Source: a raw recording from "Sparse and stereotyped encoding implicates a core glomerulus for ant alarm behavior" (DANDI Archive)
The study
The authors image odour-evoked calcium signals in the antennal lobe, the first smell centre of the brain, in living clonal raider ants (Ooceraea biroi). They ask how alarm pheromones are represented across glomeruli and how alike this is between individuals. General odorants and a paraffin oil control were also tested.

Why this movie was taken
It is one trial of the general odorant set, in a 60-day-old adult worker (ant5, 11 October 2022). Propionic acid (48%) was given from 2.3 to 7.3 s. Olfactory sensory neurons express GCaMP6s (ObirOrco-QF2, 15xQUAS-GCaMP6s), which brightens as calcium rises in their axons. Right antennal lobe; up is lateral, right is anterior, though the picture may be rotated or mirrored. Left panel: fluorescence, dim planes brightened. Right panel: largest rise over the first two volumes among the planes, black 0% or less to white +213%; falls are not shown. Both are projections of 8 of 33 planes (35-140 µm deep), so depth is lost. Sideways shifts were corrected per plane, but not depth drift or bleaching; movement can cause speckle, patches or bright edges at right. 40 volumes, about 1.2 s apart, 0 to 47.18 s; 0.385 µm per pixel.

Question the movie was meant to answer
Does calcium in the sensory axons change around the propionic acid stimulus, and if so where, when and for how long?

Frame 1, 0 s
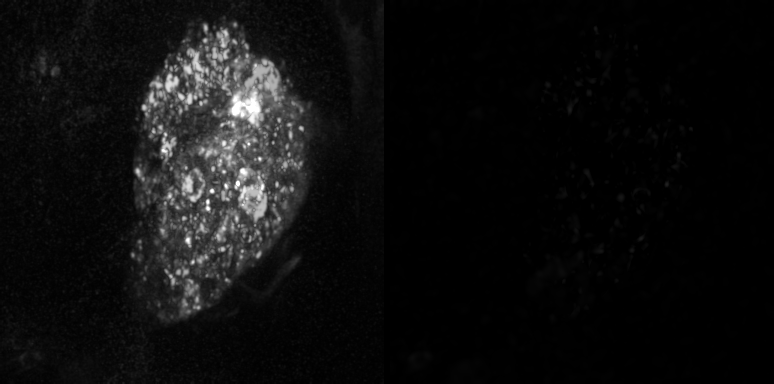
The axon terminals of olfactory sensory neurons fill this antennal lobe, which in the clonal raider ant contains roughly 500 glomeruli. Each neuron's cell body sits in the antenna. In insects, neurons sharing a receptor generally converge on one glomerulus, where they pass odour information to projection neurons and local interneurons. When odour opens receptor channels, spikes invade the terminals, voltage-gated calcium channels open, and GCaMP6s brightens. An odour should therefore appear as a set of glomeruli lighting up.

Propionic acid, due at 2.3 s, is an interesting probe: in flies, many acids are sensed largely by ionotropic receptors that work without Orco, whereas GCaMP here is driven by the Orco promoter. A weak or sparse response is thus possible, though 48% acid is a strong stimulus.

The lobe is now at rest, before odour. GCaMP outlines an oval neuropil with densely packed puncta, a few brighter glomerulus-sized patches toward the lateral side, and ring-like profiles more centrally. That uneven glow mixes reporter level, axon density and resting calcium, so it does not by itself mean activity. The change map is nearly black, with faint scattered specks, as expected because this volume is part of its own baseline.

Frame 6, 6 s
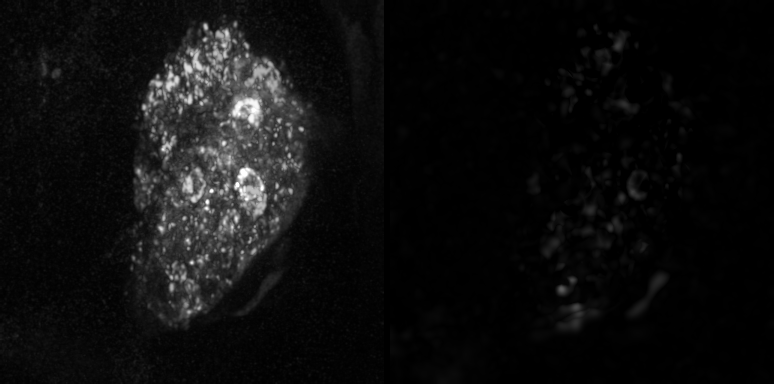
About 4 s into the propionic acid, the sensory axons show no clear glomerular response yet. That is not unusual: in related recordings from this ant line, calcium responses were typically not detected in the first five volumes, about 5 s here (PMC11265976). Most of what changed looks like the brain shifting in depth. Faint gains appear in the medial half of the lobe at 4 s, then concentrate along the medial border at 5 s and scatter across the lobe by 6 s. Terminals driven by sustained odour would more likely keep the same glomeruli lit.

Other structures point the same way. The bright lateral glomerulus dims by about a fifth as it opens from a filled patch into a ring, a fall the change map cannot show, and a large central one gains a brighter rim, as if sliced at a new level. In honeybees, sensory axons from one sensillum type branch mainly in the outer regions of glomeruli (PMC4148592), so a deeper cut could look hollow. A strand outside the neuropil, where no glomeruli lie, also changes shape and rises, and the medial border had already flickered around odour onset.

Struggling or haemolymph pumping could move the brain this way. Lower calcium in the dimming glomerulus, or a weak response in that central rim, remains possible.

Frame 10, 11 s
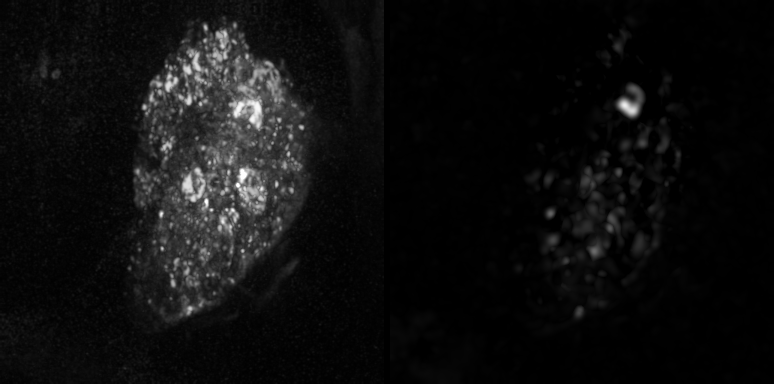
A first credible calcium response has appeared: sensory terminals at one lateral site brighten near the end of the odour. The strongest part gains about 20% at 6 s, 75% at 7 s and nearly 160% at 11 s. The site lies in the hollow of the bright lateral glomerulus, whose own bright rim does not gain, so it may be that glomerulus's less densely labelled part or a dimmer neighbour at another depth. Between 6 and 10 s the rest of the lobe is unusually still and the strand outside it nearly constant, so depth drift is a poor explanation for the climb.

This start is near the usual latency in related recordings, whose authors averaged peaks over about 10-16 s (PMC11265976), so it need not mean weak drive. A second acid trial from this ant lights the same two-lobed site, a little later, whereas an ethanol trial does not, though that trial began with this area looking dimmer. Lingering vapour, continued firing or slow calcium clearance could sustain the gain after 7.3 s.

At 11 s the brain shifts more strongly: patches scatter across the central and medial lobe and the outside strand dims. The central rim's faint gain fades with such changes and looks like movement, but the lateral climb passes through without a step. A small spot just medial to it has been rising since 10 s.

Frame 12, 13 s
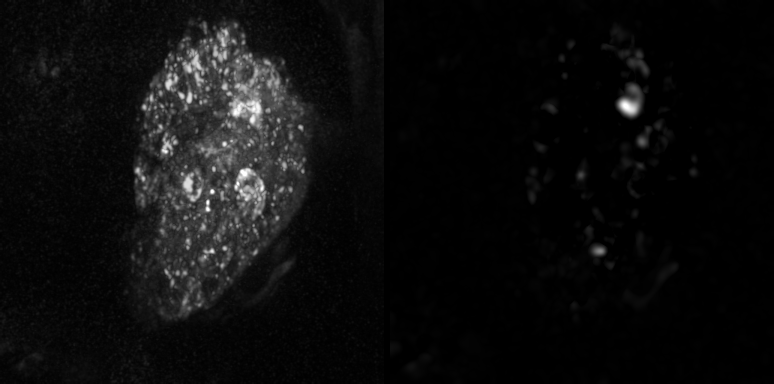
The sensory terminals at the lateral site keep their calcium high at 13 s, nearly 6 s after odour offset, and the gain still edges up, reaching about 180% in its strongest part. GCaMP6s and calcium clearance are slow, but alone they should give a decay, so continued firing, perhaps driven by lingering acid vapour, is more likely.

The lobe as a whole has meanwhile dimmed by roughly a sixth since the start, a fall hidden from the change map. An ethanol trial in this ant dims less, about 6% by now. Bleaching, movement or lower resting calcium could contribute; in young ants propionic acid slightly lowers the signal in two glomeruli (PMC11265976).

The central and medial patches seen at 11 s mostly vanish by 12 s, too broadly and abruptly to suggest a coordinated glomerular response; they fit a brief brain movement. Movement continues: the ring profile of the bright lateral glomerulus closes into a patch, central glomeruli change shape, and the strand outside the lobe faintly rises again at 13 s.

Two small spots stand out. The one just medial to the responding site rises smoothly and holds, like a second, weaker response. The one deeper in the medial lobe jumps from volume to volume, as a bright axon cluster shifting in depth would.

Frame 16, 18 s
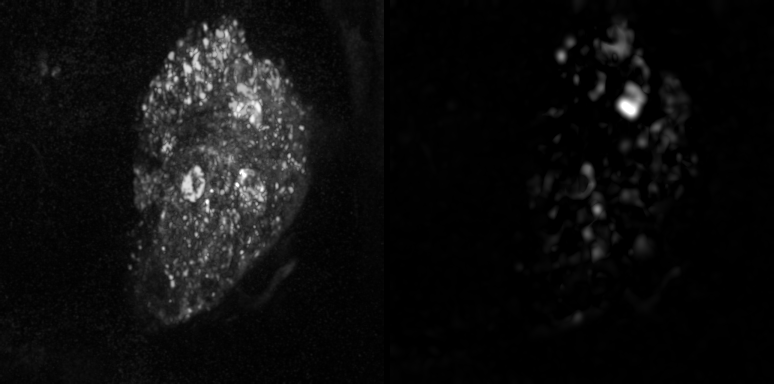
The sensory terminals at the lateral site are still gaining: averaged over the site, the rise grows from about 85% at 13 s to about 120% at 18 s, nearly 11 s after odour offset, and its brightest part reaches the display ceiling. Lingering acid or prolonged firing could sustain calcium this long. The related study summed glomerular responses from the sixth volume to the end of each trial (PMC11265976), so late signal is not out of place. The raw signal here looks no brighter, but that is weak evidence against calcium, because the brighter rim around the site dominates the projection and is itself dimming.

A slow change in depth remains a rival, and the brain clearly moves again. The strand outside the lobe rises at 15-16 s and then fades. By 18 s one large central glomerulus opens into a bright ring, its neighbour loses its outline, and patches scatter across the lobe, as at 11 s. The rising central rim therefore probably reflects a new slice through its shell. The lateral gain shows no matching reversal.

The deeper medial spot peaks at 16 s and then loses half its gain, favouring movement, whereas the spot just medial to the lateral site stays steady through the shift, as a weak, lasting calcium response would.

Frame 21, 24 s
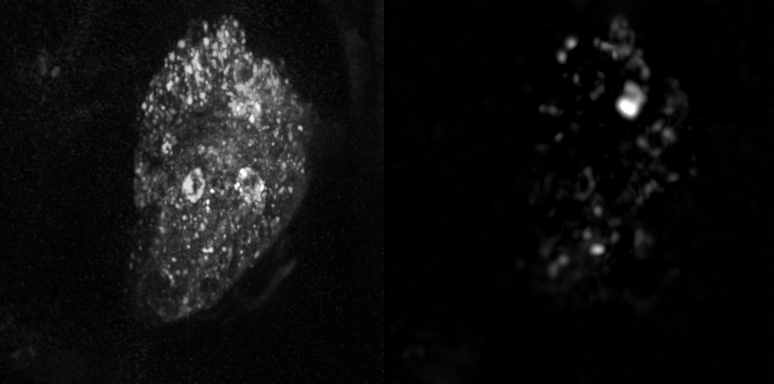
The calcium rise in the sensory terminals of the lateral site has reached a plateau: averaged over the site it stays at 119-131% from 18 to 24 s, nearly 17 s after the acid ended, though its brightest part is at the display ceiling, hiding small changes there. Prolonged firing, perhaps fed by lingering vapour, is the likelier explanation; a lasting change in the depth at which this glomerulus is sliced cannot be excluded. A second acid trial in this ant also holds a plateau here, which argues against a chance displacement, although both trials share some of the smaller patches and could share a drift.

The brain makes another, reversible shift. The strand outside the lobe rises at 21-22 s, while the central rim fades and a faint haze spreads medially; by 24 s the strand dims and the rim partly returns. The deeper medial spot reappears at 19 s, weakens at 22-23 s and is strong again at 24 s, roughly opposite to the strand, supporting movement rather than firing. The lateral gain ignores this swing, as does the small spot just medial to it, so these brief shifts do not produce either. A faint ring of patches around that spot persists from 21 s, perhaps another shell newly in view.

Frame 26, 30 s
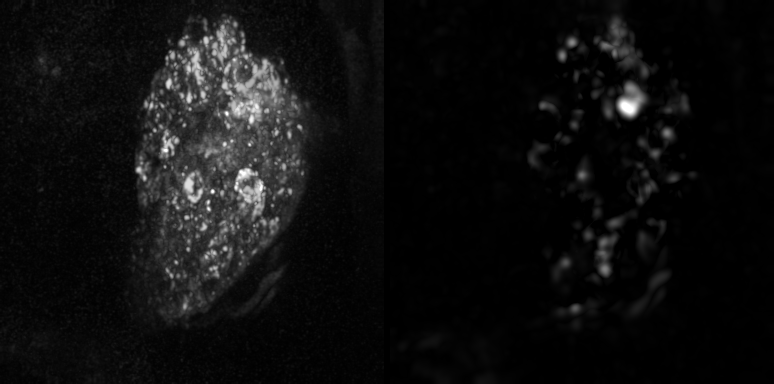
The sensory terminals at the lateral site begin a slight recovery: after holding to 28 s the gain eases by about 7% of its height at 29-30 s, nearly 23 s after the acid ended, and less of it sits at the display ceiling. The small spot just medial to it falls more clearly, from about 45% to 35% between 24 and 30 s. Calcium slowly clearing, as vapour disperses or firing wanes, could explain both; a drift in the depth sampled could too.

Elsewhere the brain keeps shifting. The strand outside the lobe rises at 25-27 s, fades at 28 s and returns, looking doubled, by 29-30 s. From 28 s the large posterior central glomerulus changes profile, and the deeper medial spot gives way to a short chain of patches. By 29-30 s, arcs flank a dark, rounded area at the posterior edge, probably a glomerular shell cut at a new level rather than newly active axons.

The deeper spot and strand are both strong at 27 s, so their opposite relation noted at 24 s does not hold. Movement is still plausible for the spot, but that argument for it is weaker.

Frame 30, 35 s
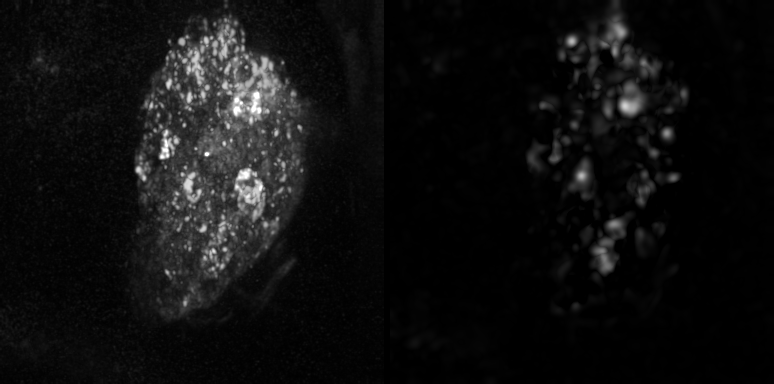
The brain shifts back and forth, and for the first time the lateral site's gain clearly follows. Its gain is strong at 31 s, eases slightly at 33 s, returns at 34 s and drops markedly at 35 s. The strand outside the lobe is doubled at 30-31 s and 34 s, but dim and single at 33 s and 35 s. A spot beside the posterior central glomerulus does the opposite, disappearing at 34 s and strengthening at 35 s, while the medial chain merges into a patch at 33 s and 35 s.

The raw puncta of the bright lateral glomerulus sharpen and brighten just as the gain falls, so the sudden drop at 35 s is not good evidence that its terminals are clearing calcium. Depth displacement, perhaps from pumping or muscle contraction, fits better. These shifts now modulate a gain that rode through the earlier ones.

Beneath them the signal seems to be fading slowly: the high values at 31 s and 34 s are below the plateau held to 28 s, and the small spot just medial to the site, which swings little with the brain, also declines. Calcium slowly clearing would do this, though continued drift could add to it.

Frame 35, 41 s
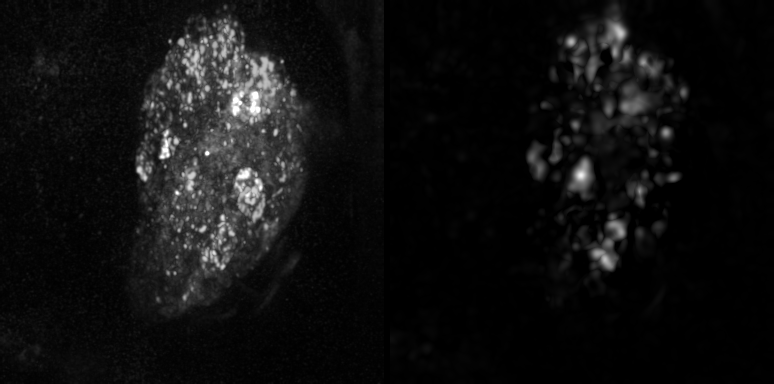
The brain keeps shifting back and forth, and nothing suggests that the terminals are responding anew, some 34 s after the acid ended. The lateral site's gain strengthens at 36 s, eases through 38-39 s, returns at 40 s and fades to a diffuse patch at 41 s. The rebounds show that the sudden drop at 35 s was mostly not calcium clearance, and the fall within one volume at 41 s is rather fast for GCaMP6s.

The other structures repeat the earlier pattern. At 40 s the strand outside the lobe broadens and looks doubled, while the spot beside the posterior central glomerulus shrinks. At 41 s the strand dims, the spot reaches its strongest, and that glomerulus loses much of its outline. Raw puncta in the lateral glomerulus again sharpen as the gain drops. Different depths of these shells are probably moving through the imaged planes.

Each rebound is lower than the last, about 111% at 34 s, 96% at 36 s and 87% at 40 s, so a slow decline probably underlies the swings. Calcium returning toward rest could produce it, and the small spot just medial to the site declines too, but positions are not repeated exactly, so drift may contribute.

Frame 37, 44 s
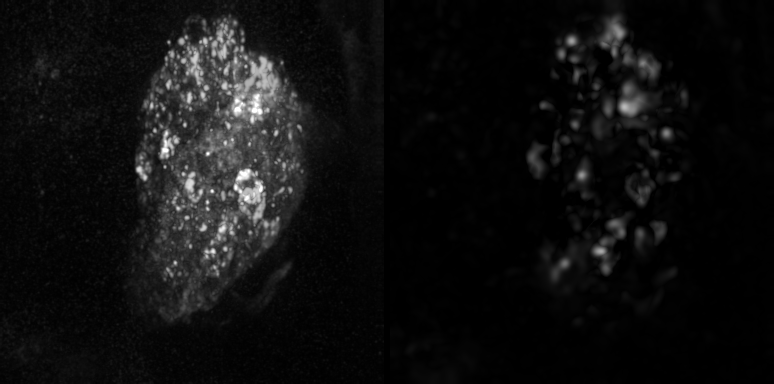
The brain swings back, and the lateral site partly regains its gain, more than 36 s after the acid ended. A fresh burst of firing in its terminals is unlikely: as the gain concentrates along one side by 44 s, the spot beside the posterior central glomerulus shrinks and that glomerulus regains its outline in the raw signal. The large central glomerulus also recovers a ring-like rim, and paired arcs reappear medial to it, as expected if glomerular shells return to an earlier depth.

The strand outside the lobe moves first, broadening and rising at 42 s while the lateral gain is still low and the spot still strong. The tissue therefore does not simply flip between two positions; it probably passes through intermediate ones or deforms unevenly. A patch also grows at the posteromedial edge from 42 s, probably tissue newly in view, though local calcium activity cannot be excluded.

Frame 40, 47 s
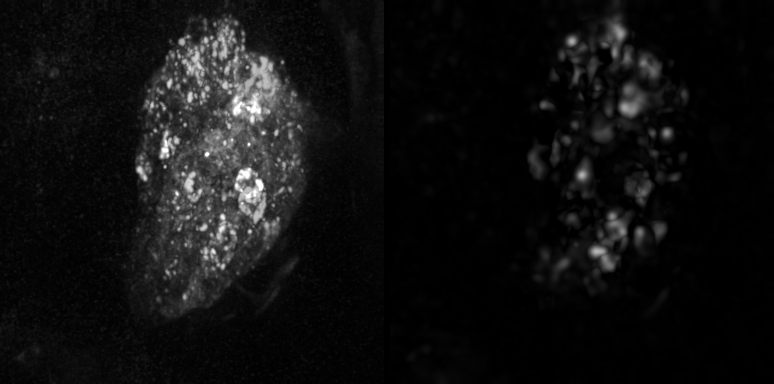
The brain is still shifting as the recording ends, and the lateral site never settles back to its pre-odour level, 40 s after the acid stopped. Its gain eases at 45 s, peaks at 46 s and eases again at 47 s, while a rounded patch just medial to it does the reverse, nearly vanishing at 46 s and becoming clearest at 47 s. Such one-volume exchanges fit glomeruli moving through the imaged planes better than firing. The large central glomerulus likewise goes from ring to filled profile at 47 s. The posteromedial patch almost disappears by 45 s and partly returns at 46 s, which weakens the local calcium activity I left open at 44 s.

Overall, the lateral site remains the strongest candidate response. It climbed from 6-7 s through a still period, held to about 28 s and has since fallen to a little over half its plateau, as the small spot beside it fell to about a third. A lasting, slowly fading calcium rise explains this best, with movement laid over it late, but its exact duration cannot be read. A second acid trial in this ant lights the same site and an ethanol trial does not, which supports an acid response; paraffin oil trials and a structural marker would test it.

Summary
Olfactory sensory neurons carry odour signals from the antenna to glomeruli in the antennal lobe, where spikes open calcium channels in their terminals and GCaMP6s brightens. At rest (0 s) the axons glow unevenly and the change map is almost black. During most of the propionic acid stimulus (2.3-7.3 s) no clear set of glomeruli lights up; the early patches mainly fit a brain shifting in depth. From 6-7 s terminals at one lateral site, in the hollow of the brightest lateral glomerulus, gain signal while the rest of the lobe is unusually still. The gain passes 150% at 11 s, keeps growing to about 18 s and holds to about 28 s, more than 20 s after the acid ended. A small spot beside it rises from about 10 s and holds to about 24 s. The lobe as a whole dims by about a sixth by 13 s, then partly recovers.

Brain movement matters more later. From about 28 s glomerular profiles change more widely, and from 33 s the lateral gain falls and rebounds as other structures change in step, each rebound to 40 s lower than the last. By 47 s it is a little over half its plateau.

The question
The movie answers this largely, but not with certainty. Where: one lateral site, with a weaker spot just medial to it; other patches fit movement better. When: it starts at 6-7 s, about 4 s after nominal odour onset, near the usual latency in related recordings, where responses were typically undetected in the first five volumes (PMC11265976). How long: more than 20 s beyond the odour, then a slow decline still incomplete at 47 s; late swings follow movement, so the decay time cannot be read. A second acid trial in this ant lights the same two-lobed site and an ethanol trial does not. That supports an acid response, but the ethanol trial began with this area looking dimmer and the two acid trials may share a drift.

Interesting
1. The response is sparse and outlasts the odour. In related ants propionic acid activated only one of six followed alarm-sensitive glomeruli (PMC11265976). Acids may be sensed partly by ionotropic receptors outside the labelled axons, although in another ant some Orco neurons also express the co-receptor Ir8a (PMC11160473). Lingering vapour or continued firing could prolong it. Confidence: moderate that calcium rose, low for cause. Test: paraffin oil, a dose series and measured odour arrival and clearance.

2. The gain fills the hollow of the bright lateral glomerulus, not its bright rim, with the same two-lobed shape in a second acid trial. The active terminals may belong to a less densely labelled part of it or a dimmer neighbour at another depth. Confidence: high for the shape, low for its identity. Test: image single planes finely in depth with a calcium-independent label, then stain the axons.

3. The lobe dims by about a sixth after the acid, more than in ethanol, and partly recovers, so bleaching alone is a poor explanation. Inhibition of resting release and calcium, or the repeated brain movement, could cause it. Confidence: high for dimming and movement, low for cause. Test: compare oil trials while tracking a structural marker and filming the body and heart.

